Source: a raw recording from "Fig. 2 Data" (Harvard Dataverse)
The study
The project measures fluorescent-protein maturation times in living cells. In this experiment, bacteria (E. coli, inferred) of three strains share an agarose microfluidic chip: mut1 and mut2 (inferred GFPmut1 and GFPmut2) and MG (inferred parent without GFP, an autofluorescence control).

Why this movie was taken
It is one of 20 tracks cropped by the authors from five fields, not chosen for a particular event; this is mut2, field 5, track 3. The promoter is not recorded. The track is 100 µm long and 1.2 µm deep, with flow gutters at its ends (layout inferred); M9-based medium, logged 34.5 (°C inferred), 40x objective. Top: phase contrast, cells dark. Bottom: GFP channel, same place and time, brighter means more signal, including autofluorescence. 300 frames, 3 min apart (unit inferred), 0 to 897 min; 0.099 µm per pixel. No stimulus or medium switch is recorded. Fluorescence is smoothed and background-subtracted per frame, with fixed contrast and no bleaching correction; uneven glow may remain. Loose cells outside the track may be another strain.

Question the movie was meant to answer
How do growth, division and GFP-channel signal of cells in the track behave over time?

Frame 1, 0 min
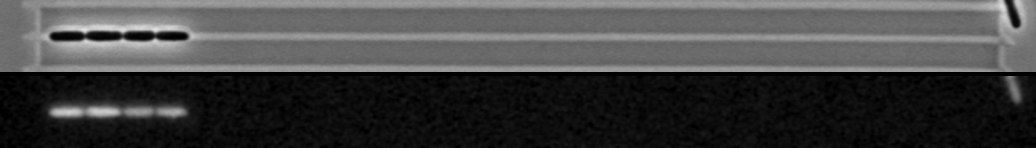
The system is a single-file lineage of bacteria, presumably E. coli, held in a shallow agarose track that lets nutrients diffuse in and keeps each cell in line with its relatives. Such rods lengthen along their sides and split at midcell through the FtsZ ring, so offspring stay end to end and the file grows from within until outer cells are pushed into the gutters and flushed away. Each cell's GFP signal is a balance: newly made protein must fold and oxidise its chromophore, using oxygen, before it glows, while growth and division dilute this usually stable protein. The movie therefore tests whether growth stays steady and whether production keeps pace with dilution.

At the start, four cells, each about 3 to 3.6 µm long, sit near one end of an otherwise empty track. Their dense, evenly dark bodies suggest healthy cells, though one frame cannot show growth or how close each cell is to dividing. All four give GFP-channel signal, and the two nearest the track end are about a third brighter than the other two. That pairing suggests two sister pairs that inherited different GFP amounts, but ancestry is a guess. The loose cell in the far gutter also glows, more weakly, and may belong to another strain.

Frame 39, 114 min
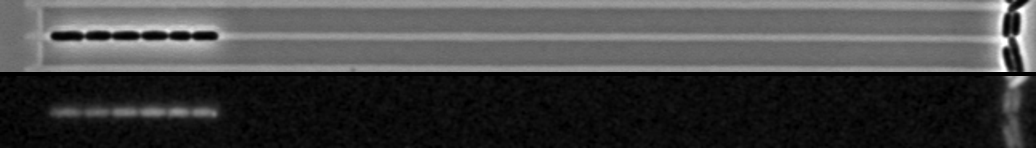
The lineage is growing and dividing in near-synchronous waves, at about 12 to 21, 45 to 57 and 84 to 93 min. Average cell length swings from about 3 µm to just over 2 µm and back, and four cells at 39 min become seven plus one leaving by 57 min. From 93 to 114 min the inner four cells lengthen only about 1.2-fold, so growth may be slowing.

The file stays short because cells exit by the nearer gutter. Numbers fall between waves, and a cell is caught in the track mouth at 57 min, while the inner edge advances only about 3 µm. Growth probably pushes most easily along the short way out.

GFP signal ends lower and more even than at the start. Loss of the brighter end cells explains only part of this, because the innermost cells, which stay, also lose about a quarter of their signal; dilution outpacing production, or bleaching, must add to it. A small bright spot at the innermost pole from about 90 min could be protein aggregated at an old pole, as known in E. coli, or a small fragment lying against that pole. The far-gutter cells vary widely in brightness, consistent with mixed strains, and none has colonised the track.

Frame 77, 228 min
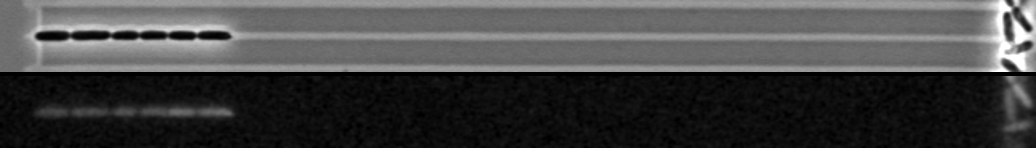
The lineage now grows more slowly while still losing its outer members. The innermost line divides near 147 and 198 min, about 50 min apart, and the inner three cells lengthen only about 1.25-fold from 171 to 189 min, a doubling in roughly 50 min. Newborn cells are only about 1.8 to 2 µm long, as expected when E. coli grows more slowly. Division gives seven cells by 210 min; loss through the near gutter leaves six, and the inner edge has advanced only about 1.3 µm.

One branch becomes clearly brighter in GFP. A moderately bright cell at 132 min probably gives rise to the bright neighbouring pair at 153 min, the outermost two by 171 min and gone by 189 min. Such a family-specific rise suggests a transient expression burst passed to both daughters, faster than dilution. Meanwhile even the innermost cells, which never leave, lose about a third of their GFP before levelling off near 190 min. Slower growth dilutes less, so production probably fell more than growth did, unless bleaching contributed.

When the file slides about 1 µm outward at 126 min, the bright spot stays behind as a tiny separate body. It therefore lies outside the innermost cell, and a minicell or shed fragment fits better than an aggregate.

Some far-gutter cells look pale, either damaged or tilted out of focus; those in the track stay dense.

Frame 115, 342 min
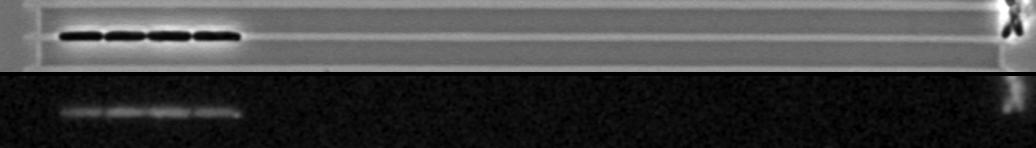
The innermost cell is continually reseeding the whole file. Following growth outward from the inner end, all four cells at 342 min probably descend from the single innermost cell at 246 min, because growth between keeps displacing outer relatives into the near gutter. Growth has also quickened: the inner four lengthen 1.4- to 1.5-fold in 18 min twice (228 to 246 and 324 to 342 min), a doubling in about 31 to 35 min, and the innermost line divides near 255, 285 and 312 min, about 30 min apart. At 342 min they are about 4.2 to 4.6 µm long, probably close to division.

Modestly brighter GFP branches ride this conveyor over a file whose average signal stays low. A brighter inner cell at 246 min probably leads to a bright pair at 285 min and the outermost cell at 303 min, which is expelled by 312 min while still bright. A second inner cell brightens by 303 min; its two daughters stand out at 324 min, then fade toward their neighbours by 342 min. Expression differences therefore end both by expulsion and by fading.

From 309 to 327 min the inner edge advances about 2 µm, then returns after a departing pair has left, so the file slides freely. The innermost cell slides past the bright spot, which stays put: the spot is a separate body, first pushed inward and now lodged.

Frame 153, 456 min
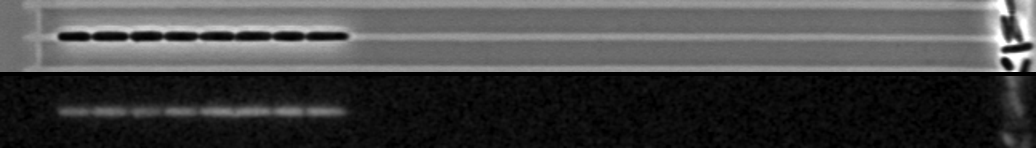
The file is now gaining ground inward, lengthening from about 17 to 28 µm as its inner edge advances about 10 µm. Elongation of the inner family, roughly 1.4- to 1.6-fold between views, implies doubling in about 30 to 36 min. Most new growth still leaves by the near gutter: by position, all eight cells at 456 min probably descend from the innermost cell at 360 min. A longer file likely meets more drag on the outward route, so more expansion goes inward.

Division timing splits by family. The innermost cell reaches nearly 6 µm by 417 min, perhaps already constricting, while its neighbours have divided; at 438 min its two descendants are about twice their relatives' length, then divide by 456 min.

GFP recovers across the whole file, rising from about 25 to 45 counts between 342 and 420 min and easing to about 35 by 456 min. Growth is no slower, so production must have risen, and the recovery shows that the earlier low was not simply irreversible bleaching. A still brighter branch reaches the outer end by 399 min and is gone by 417 min; the late-dividing family later becomes modestly brighter than several neighbours.

The small bright spot stays put as cells push past, as stuck debris would.

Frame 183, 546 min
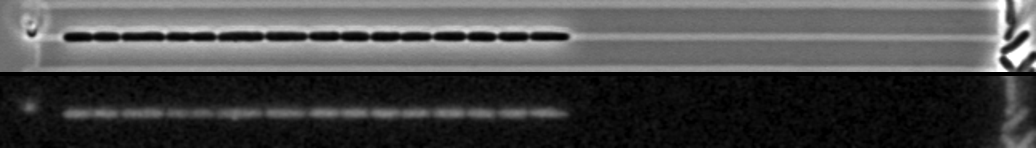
The lineage is turning from a treadmill into a colonising file: it lengthens from about 28 to 50 µm, eight cells become about 15, and the inner edge advances about 22 µm, faster in the second half. Elongation is unchanged, about 1.35-fold per 15 min (doubling in roughly 35 min), so the acceleration comes from more retained cells pushing inward, probably against greater outward drag. Most of the new mass is still lost outward, but the innermost cell at 456 min now probably founds only half the file, with its next one or two neighbours founding the rest.

One family delays division without slowing growth. The second innermost cell at 456 min reaches about 7.4 µm by 501 min, becoming the brightest in GFP, then splits by 516 min and again by 531 min, restoring normal length. Its GFP contrast then largely fades, although its own signal falls only slightly: its neighbours brighten from about 25 to 37 counts by 531 min. Expression therefore rose in the relatives, rather than dilution simply erasing a burst.

The bright spot stays fixed as cells pass, supporting stuck debris.

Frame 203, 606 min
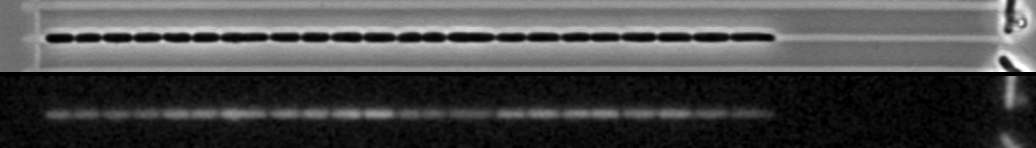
The lineage now drives its own front inward: the file lengthens from about 50 to 72 µm, 15 cells become 22, and the inner edge advances about 20 µm, to some 21 µm from the far gutter. Its speed rises from about 0.28 to nearly 0.5 µm/min, without clearly faster growth. A neutral point explains this: one family boundary stays nearly still while cells beyond it move inward and cells outside it outward. The innermost two cells at 546 min probably found the eight beyond that boundary at 606 min, a doubling in about 30 min, so the front accelerates as this group expands. Over half of new mass still leaves by the near gutter.

GFP forms a mosaic of families. A bright branch rides outward and is gone by 606 min; a dim family near the middle stays dim through roughly one doubling, suggesting inherited expression differences.

Gaps between outer cells at 567 min suggest they are not always tightly compressed; gutter flow may tug them outward.

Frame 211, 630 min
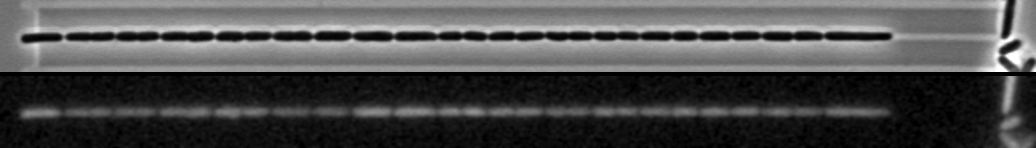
The lineage keeps taking new track, but the advance has stopped accelerating: the file lengthens from about 72 to 86 µm and its front moves nearly 12 µm at a nearly steady 0.48 µm/min, leaving about 10 µm to the far gutter. Growth has not obviously slowed. The innermost eight cells at 606 min lengthen about 1.6-fold, a doubling in roughly 34 min. Instead, the neutral point has shifted inward by about two cells: the family boundary I identified now moves outward, while one nearer the front stays almost still until about 621 min. Fewer cells therefore push inward, probably as drag on that side increases.

About seven outer cells leave by the near gutter. A brief gap among outer cells at 618 min again suggests flow may tug them out.

The innermost cell reaches about 6.5 µm without clearly separating, although most neighbours have divided. Half of the dim GFP family appears to brighten while the other half stays dim, suggesting inherited expression can diverge within one cycle.

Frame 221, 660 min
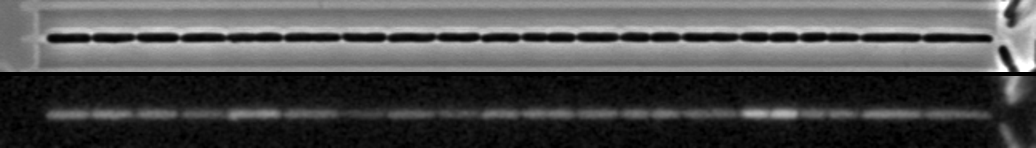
The lineage has almost filled its track. The file lengthens from about 86 to 93 µm and its front advances nearly 10 µm, stopping within about 1 µm of the far gutter. Speed falls to roughly 0.32 µm/min, although the family of the four innermost cells at 639 min lengthens 1.6-fold by 660 min, a doubling in about 32 min. The slowing is therefore mechanical: the boundary between the third and fourth of these cells stays nearly still, so only the inner three drive the front. At that doubling rate, about nine-tenths of new mass must leave by the near gutter.

The long innermost cell divides by 636 min into daughters of about 4.1 and 3.2 µm; both keep elongating at similar rates, preserving this inequality.

GFP rises in the fourth cell between 639 and 654 min, and by 660 min it has two similarly bright daughters beside dimmer relatives. Production or maturation probably outpaced dilution in this cell before division shared the product.

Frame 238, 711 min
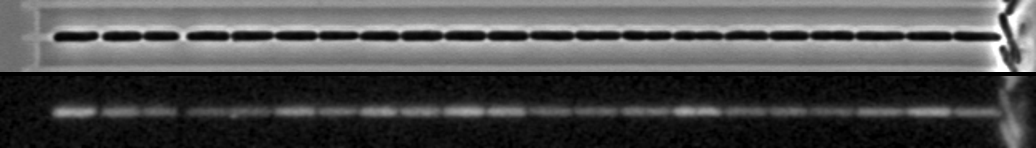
The lineage reaches the far gutter, then becomes a one-way conveyor. By 669 min the innermost cell has divided and its leading daughter is swinging into that gutter. From 678 min its sister's inner pole stays fixed at the mouth, where a gutter cell lies crosswise. That cell, possibly the expelled daughter, probably acts as a stopper. I see no further inward exit: the retained sister divides in place by 711 min, and all expansion goes outward.

Growth tolerates this blockage: the five innermost cells at 678 min roughly double in length by 711 min, a doubling in about 32 min. About the inner third of the file at 660 min probably founds all of it at 711 min.

The bright GFP pair becomes four cells by 693 min, and its contrast shrinks from almost twice the file average to about a third above it, so dilution outpaces production for a time. The loss is unequal: daughters of the outer member come close to their neighbours by 711 min, while those of the inner member stay clearly brighter. Nearer the stopper, one daughter of the retained sister brightens while the other stays dim, again suggesting rapid divergence in expression.

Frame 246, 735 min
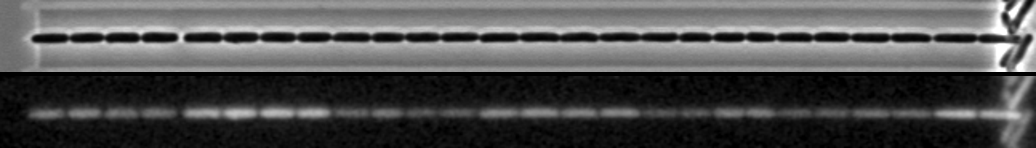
The lineage is a two-ended conveyor again, so my one-way description held only briefly. By 720 min the innermost cell has pushed past the gutter cells that had lain across the mouth. It divides around 723 min, both daughters are gone from the track by 732 min, and the next family's leading cell is protruding by 735 min. The outer boundary of the third-innermost cell at 714 min stays almost still until 732 min, so probably only about three cells drive this exit; most growth still leaves by the near gutter.

Growth continues, with two tracked families lengthening 1.6- to 1.8-fold in 24 min (doubling in roughly 28 to 35 min). Most cells divide between 714 and 726 min, raising numbers from the low twenties to about 30 before outward loss, so division timing remains partly synchronous.

The brightest GFP pair, which probably descends from the inner member of the pair bright at 660 min, becomes four bright cells. Its signal rises from about 57 to 68 counts between 714 and 726 min despite growth, so production here exceeds dilution and an inherited high state has outlasted two divisions. The half descended from the outer member stays near the file average. Another bright family rides outward and is lost by 732 min.

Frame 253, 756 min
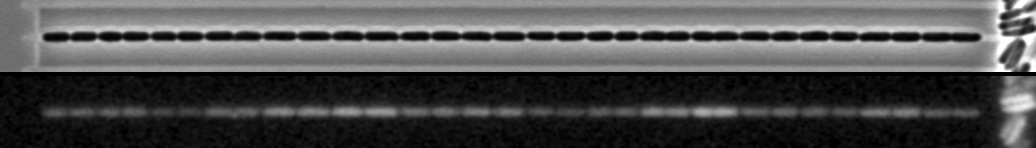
The file again empties from both ends as another division wave replaces its losses. At the far gutter, the protruding cell leaves by 738 min. Its bright neighbour lengthens, divides by 750 min, and both daughters lie side by side in the gutter by 756 min, so bright GFP marks this exit clearly. Behind them, the outer boundary of the third-innermost cell at 738 min stays almost still, supporting my estimate that about three cells drive this exit. Meanwhile about eight outer cells leave by the near gutter, including all four of the bright family, whose contrast lasts until expulsion.

Growth is steady: two inner families lengthen 1.4- to 1.5-fold in 18 min (doubling in roughly 31 to 35 min). Most divisions fall between 744 and 756 min, about 30 min after the last wave, so timing remains partly synchronous.

GFP again diverges among relatives: in a moderately bright central family, the outer half stays bright while the inner half fades. Nearer the far end, one of two sisters becomes the brightest retained cell, probably through higher production.

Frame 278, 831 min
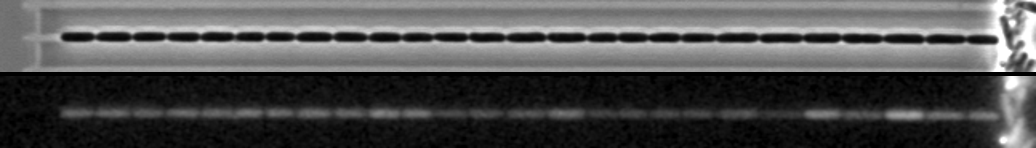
The file has settled into a steady flow-through state, with growth balanced by loss at both ends. A family boundary about 18 to 20 µm from the far gutter stays nearly still throughout: four to six cells inward of it drive that exit, up from my estimate of three, while about four-fifths of new mass leaves by the near gutter. Families lengthen about 1.3-fold per 12 min (doubling in roughly 30 to 32 min), so about one-fifth of the file at 756 min probably founds all of it at 831 min. Division waves remain about 30 min apart but are blurred: at 780 min central cells still lengthen while many relatives have divided.

Expulsion also reshapes the GFP mosaic. A cell that brightens by 780 min gives two bright daughters, gone by 819 min, while the bright innermost family leaves by the far gutter. The file is then fairly even, until two probable sister pairs near the far end each show one brighter member at 831 min. This suggests unequal expression after division, though one frame makes it tentative.

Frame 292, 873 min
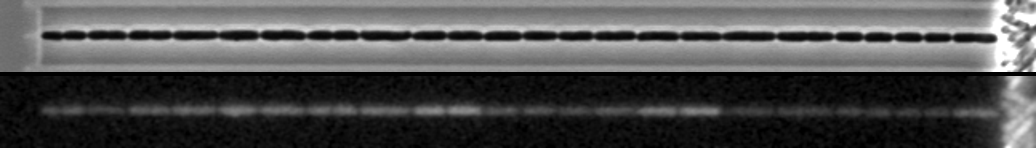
The file still balances growth against loss at both ends, but more of it now feeds the far exit. From 852 min the boundary inside one central sister pair, about 30 µm from the far gutter, stays almost still, so about eight cells drive inward by 873 min and roughly one-third of new mass leaves that way. This revises my four-fifths estimate for the near gutter to about two-thirds. More even drag on both sides could explain it; the far gutter is crowded with cells, so an emptier mouth is unlikely to be the reason.

Growth is unchanged: this pair and its mother lengthen about 1.8-fold in 27 min (doubling in about 31 min). Most cells divide around 837 to 852 min, but one inner family yields four short cells by 867 min while its neighbours remain undivided at about 5 µm.

The two bright cells at 831 min stay distinct at 837 min, then nearly match relatives on the far-gutter side by 852 min. This is mainly because the dim sister between them roughly doubles its signal while growing, so its expression rose; a dim family just on the near-gutter side stays dim. The central pair meanwhile brightens and keeps its contrast: production probably exceeds, then matches, dilution.

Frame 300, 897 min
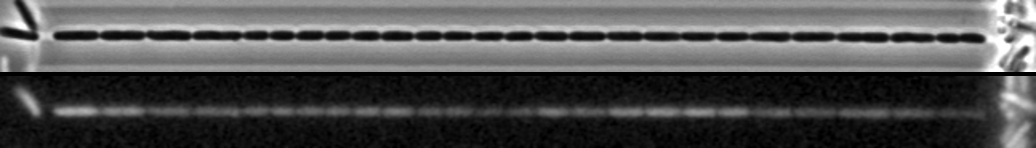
The file ends the movie as a steady two-ended conveyor, with growth still undiminished. The bright central pair lengthens from about 8.5 to 14 µm, doubling in roughly 32 min. Both members divide by about 882 min. The boundary between them still hardly moves, so the estimate holds: about one-third of new mass leaves by the far gutter and two-thirds by the near one. Gaps opening behind cells that leave at the far mouth at 876, 888 and 894 min suggest that gutter flow helps pull them free.

Division remains blurred: short central daughters coexist at 897 min with undivided cells of about 4.3 µm near the near gutter.

GFP stays raised in all four central descendants, so production probably nearly matches dilution. The brighter pair farther out instead blends into its neighbours as it rides outward. Inherited differences therefore last for varying times.

Two cells lie at the near mouth at 897 min: a tilted one that is bright in GFP, and one almost in line with the track that shows no clear GFP. The latter probably belongs to the GFP-free strain, whose tracks on this chip give about 5 counts against roughly 30 here, though it may have moved between exposures.

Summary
Bacteria, presumably E. coli, grow in single file by elongating and dividing at midcell, so growth anywhere pushes relatives toward an exit. Four cells at 0 min initially gain little ground, because most offspring leave by the near gutter and the innermost cell repeatedly reseeds the file. Growth slows from about 90 to 220 min, to a doubling in roughly 40 to 55 min, then settles at 30 to 35 min. From about 360 min the lineage retains more cells, and its front accelerates from 456 to 606 min without faster elongation. It slows again near the far gutter, reached around 660 to 669 min. A brief blockage there makes outflow one-way until about 720 min. Afterwards the file empties at both ends around a nearly stationary family boundary, with roughly two-thirds of new mass leaving by the near gutter at the end. Shifting drag probably sets that boundary. GFP falls by more than half by about 200 min, stays low until about 340 min and partly recovers by 420 min, then forms a changing mosaic of brighter and dimmer families as production, dilution and expulsion compete.

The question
The movie answers this partly. Growth is answered well: families keep elongating throughout, and the innermost line divides about every 45 to 57 min between 48 and 255 min, then about every 30 min until 375 min, so the speeding-up is real. Division stays close to growth, with partly synchronous waves (12 to 21, 45 to 57, 714 to 726, 744 to 756 min) that blur later, and occasional delays (417 to 438, 501 min). The signal is mostly GFP: GFP-free tracks give about 5 to 6 counts, against about 24 here at the lowest and 58 at the start. The first fall, about a quarter to a third within 120 min, also appears in another mut2 track and a mut1 track, so a shared cause, bleaching included, is possible. The deeper low is not shared in that form, coincides with slow growth and recovers, so lower production is more likely than dilution or irreversible bleaching. Production is never blocked, so maturation time cannot be read.

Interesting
1. Position decides which cells leave lasting descendants. At 456 min about three inner cells probably found the file of 546 min; at 756 min about a fifth of the file founds that of 831 min. Mixed strains in open-ended microchannels can likewise fix quickly to one population (PMC13674858). Drag could thus create strong genetic drift without fitness differences. Confidence is high for the bottleneck, moderate for drag. Varying track length and flow, with mixed neutral colours, would test it.

2. GFP states can outlast divisions and split between sisters. Of the bright pair at 660 min, one member's descendants stay bright until expelled around 750 min, while the other's drop to near the average by about 714 min. Inherited regulatory states or plasmid number could explain this, if a plasmid carries GFP. Confidence in the differences is high, in the cause low. A second reporter and a chromosomal insertion would help.

3. A cell reaches about 7.4 µm by 501 min, growing normally, then its family divides twice by 531 min and regains normal length. Transient division inhibition, perhaps SOS, is possible. Confidence is high for the delay, low for the cause. SulA and FtsZ reporters would test it.

